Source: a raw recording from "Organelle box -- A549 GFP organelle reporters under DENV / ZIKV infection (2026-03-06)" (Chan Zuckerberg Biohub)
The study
Live human lung adenocarcinoma A549 cells, each well carrying one GFP-tagged organelle marker, were imaged in 3D every 6 h on a spinning-disk confocal under Dengue virus, Zika virus or no infection (two uninfected wells).

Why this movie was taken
It is one of nine fields from the Dengue-infected ATP1B3 well (C5), part of a collection for comparing organelle markers across conditions; it was not chosen for what it shows. Left panel: GFP-tagged ATP1B3, a plasma membrane marker, as a maximum projection that may not span the full cell depth (gamma 0.7, fixed contrast, brightest parts can saturate). Right panel: the same field in label-free phase reconstructed from brightfield, one plane. 0.353 µm per pixel. Four frames, at 0, 6, 12 and 18 h after the first; filming began a few hours after virus was added, exact time and dose not given. No channel reports which cells are infected. Cells can move, divide or detach unseen between frames. Bleaching, drift and focus are uncorrected. Fields of one well may overlap and are not independent replicates.

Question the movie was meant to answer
Do the distribution and brightness of ATP1B3-GFP, and the shape, number and arrangement of the cells, change over 18 h in a Dengue-exposed well, and does any change differ from that in uninfected or Zika wells?

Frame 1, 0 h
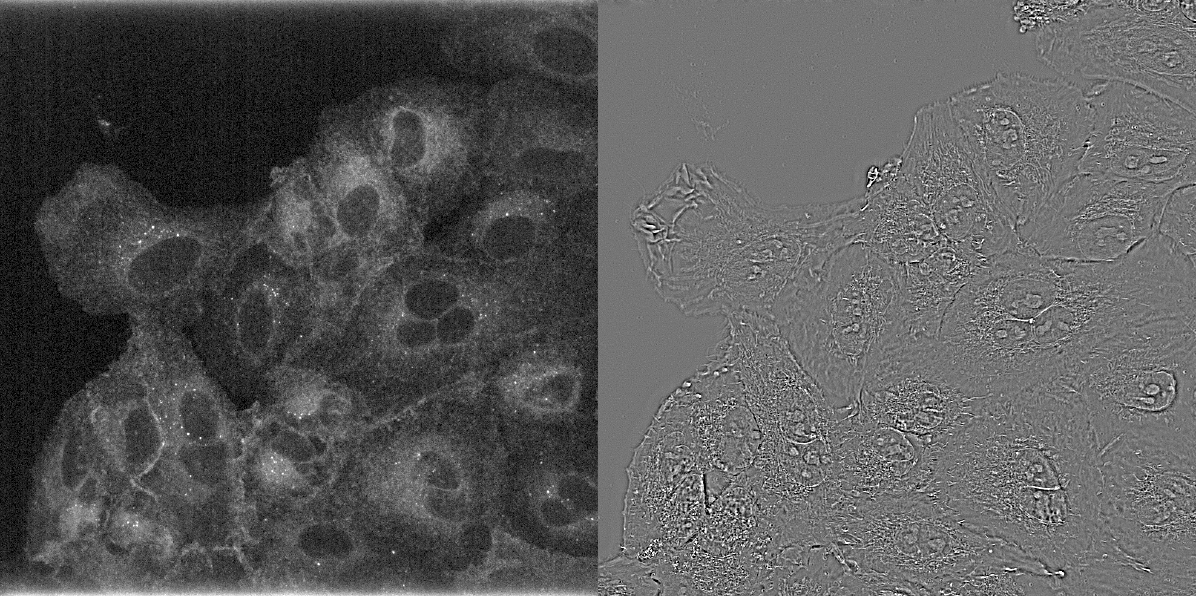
These A549 cells are lung epithelial tumour cells, and ATP1B3 is the β3 subunit of their Na,K-ATPase. From other work, β subunits pair with the catalytic α subunit in the ER, and the complex travels through the Golgi to the plasma membrane, where it exports three Na⁺ for every two K⁺ imported. Dengue enters by endocytosis and remodels ER membranes for replication, so infection could alter the pump's synthesis, delivery or recycling, or the cells' shape and survival. Any such effect must be judged against the uninfected and Zika wells.

A few hours into exposure, the cells are mostly flat, spread and attached, forming an island with a free margin. ATP1B3-GFP gives a diffuse haze over each cell, probably surface membrane seen face-on plus internal pools, and strengthens along some cell contacts, where upright or overlapping membranes add signal in projection. Nuclei stand out as dark ovals. Bright puncta cluster beside several nuclei, probably endosomes, lysosomes or Golgi-derived carriers; without a second marker, their identity is open. One cell appears to hold three nuclei or lobes, and phase shows folds at the outer edge of the protruding cell, suggesting ruffling. Widespread rounding or detachment is absent, but that cannot tell us which cells are infected.

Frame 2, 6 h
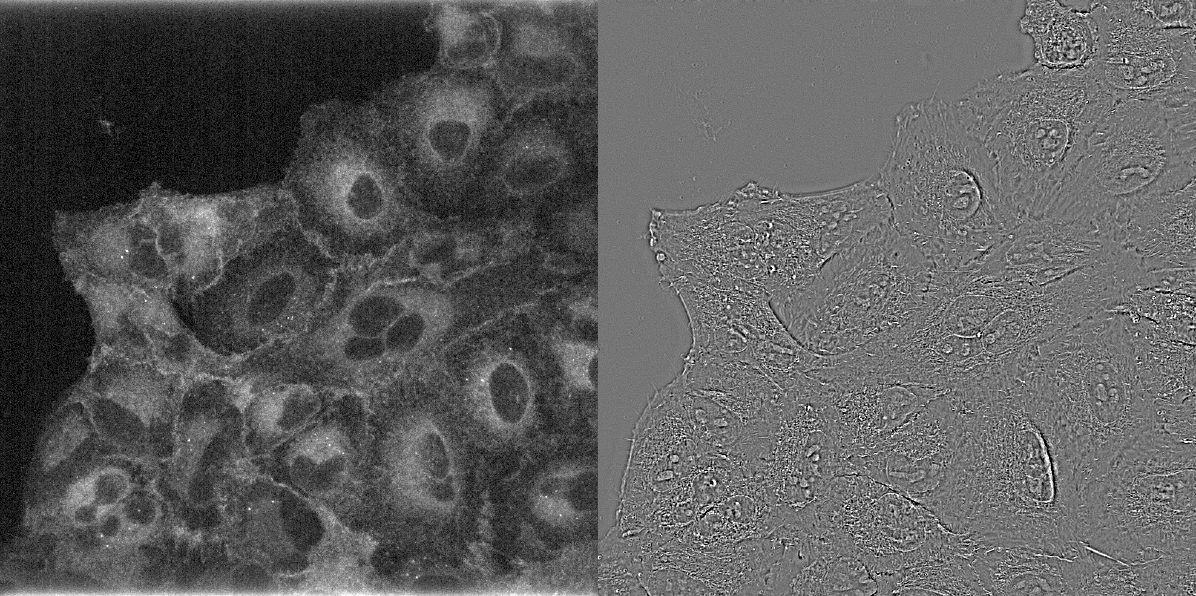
Over these six hours the A549 sheet rearranged while staying attached. The protruding cell's broad ruffled front is gone, and its single nucleus, roughly 25 µm long, is no longer found there. Smaller, more granular cells with nuclei about half that length now fill the margin. The protruding cell may have divided, or neighbours may have moved in as it retracted; the six-hour gap leaves this open. The margin is straighter, with a smooth concave arc below that suggests tension, probably from actomyosin.

ATP1B3-GFP averages about a quarter brighter over the cells and outlines roughly twice the length of contact, often as serrated lines. Taller or overlapping lateral membranes would strengthen this signal in projection; greater pump delivery or retention is also possible. Bright puncta fall by about half, while perinuclear haze is stronger in some margin cells. Trafficking may have shifted, though focus could hide puncta. Uninfected fields also lose puncta and gain marked contacts over the same hours, to varying degrees, so neither change points to Dengue.

The trinucleate-looking cell persists with its three nuclei slightly displaced, so this is a stable feature rather than a brief mitotic stage. No widespread rounding or loss is visible.

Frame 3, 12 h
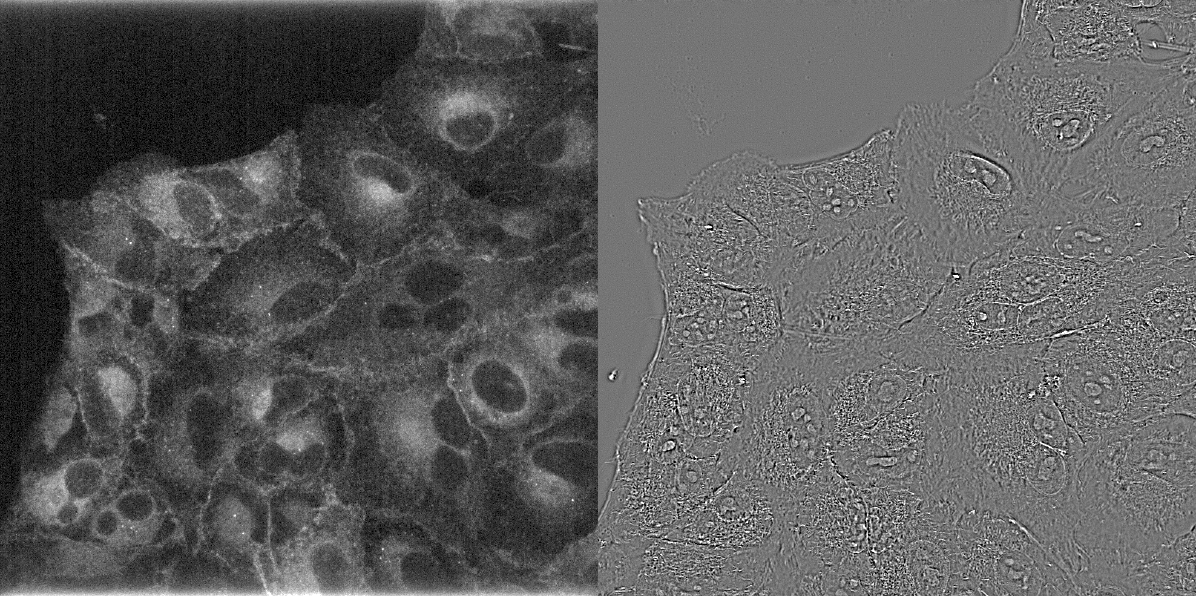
The A549 island is still spreading as an attached sheet. One margin cell has extended a broad, thin, faintly ATP1B3-positive sheet into the free space, probably an actin-driven lamellipodium, while the concave arc below has straightened outward. Cells now cover about 81% of the field, against 77% at 6 h. Serrated ATP1B3 contacts persist but have shifted, so neighbours are moving relative to each other while the sheet stays continuous.

The clearer change is internal: in several cells ATP1B3-GFP now gathers in a cap on one side of the nucleus, where at 6 h some of these cells had a more even ring. In two such cells near the margin the brightest patch rose by roughly 30 to 40%. The pump subunit may be pooling in ER, Golgi or recycling membranes. Dengue-driven ER remodelling could do this, but so could cell polarisation or a thicker region in projection. A few caps already existed, and uninfected cells show them too at this time, so a cap alone is not a sign of infection.

The three nuclei of the "trinucleate" cell lie slightly farther apart within weaker haze. Phase shows each with its own outline and nucleoli inside one granular cytoplasm, and no ATP1B3 contact crosses between them, which supports a single multinucleate cell. Widespread rounding or loss remains absent.

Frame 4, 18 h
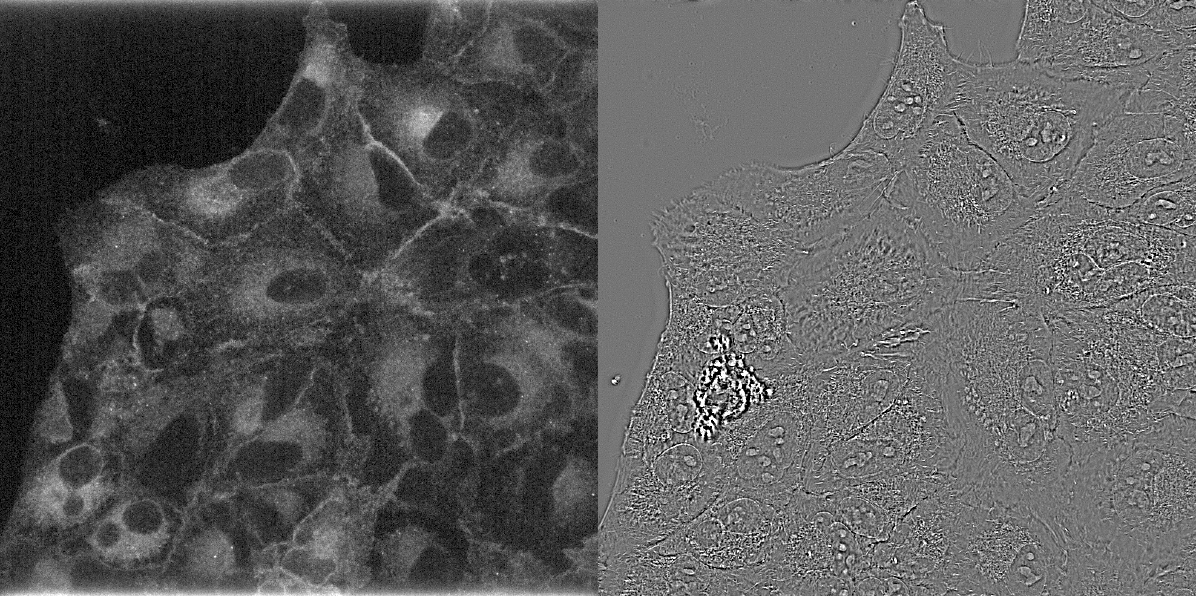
One A549 cell has migrated along and outward from the free margin while the sheet behind it stays attached. Its nucleus, recognised by a bright cluster of nucleoli, lies about 40 µm from its place at 12 h, near 7 µm per hour if it is the same cell. It now ends in a pointed tip with smooth concave edges on either side, consistent with an actomyosin-tensed border hung between anchored points. Deeper in, several ATP1B3-GFP contacts have become brighter and straighter and converge on a shared vertex, although the total length of marked contact fell somewhat. Tension with steeper or overlapping membranes may explain the bright ones; more surface pump there remains possible.

Averaged over the cells, ATP1B3-GFP fell by about a tenth. The perinuclear caps did not build up together: one strengthened beside its nucleus, while elsewhere the haze looks broader. That weakens the idea of progressive ER remodelling and fits shifting polarity or cell thickness. The trinucleate cell persists, displaced deeper into the sheet: phase still shows its three nuclei in one granular cytoplasm.

New in phase is a strongly refractile, blebbed body over the margin cells, without a matching bright ATP1B3 rim. It may be a dying cell or debris, or less likely a mitotic cell, partly above the projected slices. Uninfected fields also contain occasional rounded or refractile cells, so this one does not establish Dengue cytopathology.

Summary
ATP1B3 is the β3 subunit of the Na,K-ATPase. From other work, only assembled αβ pumps leave the ER for the Golgi and plasma membrane (PMC8192048), so the GFP signal can report surface pump and pump in transit. At 0 h the A549 cells formed an attached island with a ruffled protruding cell, GFP puncta beside several nuclei and a few marked contacts. By 6 h that front and its large nucleus were gone, smaller cells filled the margin, marked contact length had about doubled, puncta had fallen by half and GFP was a quarter brighter. By 12 h a thin sheet extended from the margin, and ATP1B3 formed stronger one-sided caps beside several nuclei. By 18 h a margin cell had probably moved about 40 µm to form a pointed tip, a few contacts were brighter and converging, and the caps had not strengthened together. Cell cover rose from about 76 to 82%, and a cell with three nuclei persisted in all four frames. Spreading, migration and perhaps tension or division may explain much of this, but none was measured directly.

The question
Partly. Within this field, ATP1B3 distribution changed: puncta became fewer (mostly 0 to 6 h), caps strengthened by 12 h and then diverged, and marked contacts peaked in total length at 6 to 12 h, with the brightest few at 18 h. Mean GFP over cells rose 25% by 6 h, then fell to near its starting level. Cell shape and arrangement changed in every interval. Cells were not reliably countable where they overlap; no mass loss is visible, and one possible dying cell appears at 18 h.

Three uninfected fields (two wells), a Zika field and a second Dengue field were compared. Fewer puncta and greater cell cover occur in all, and caps also appear in uninfected cells, so none is specific to Dengue. One possible difference is late: between 12 and 18 h mean GFP fell 11 to 13% in both Dengue fields and the Zika field but rose 3 to 5% in the three uninfected fields. With one well per virus, uncontrolled focus and no infection marker, this is a lead, not an effect.

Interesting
1. From 6 to 18 h, two adjacent margin cells contain paired round ATP1B3-poor areas, one large (about 11 to 14 µm) and one small in each. Phase shows outlines and nucleoli in the large ones, so these are probably nuclei with small companion or micronuclei. The matching pairs suggest sisters of one unequal division, which was not seen. A DNA dye and imaging every few minutes would test this, and a viral antigen stain any link to infection.

2. Several contacts meet at one bright vertex at 18 h, perhaps a site of concentrated tension or simply membrane overlap. The geometry is clear, the tension a guess. Laser cutting, or myosin inhibition with imaging every few minutes, could test it.

3. Beside the blebbed body at 18 h, a rounded GFP-positive profile sits inside a dark crescent. Phase shows nucleoli in this region and granular texture over the profile, so a nucleus bent around cytoplasm, or overlapping cells, seems likelier than an engulfed cell. Confidence is low. Membrane and DNA dyes in 3D would settle it.

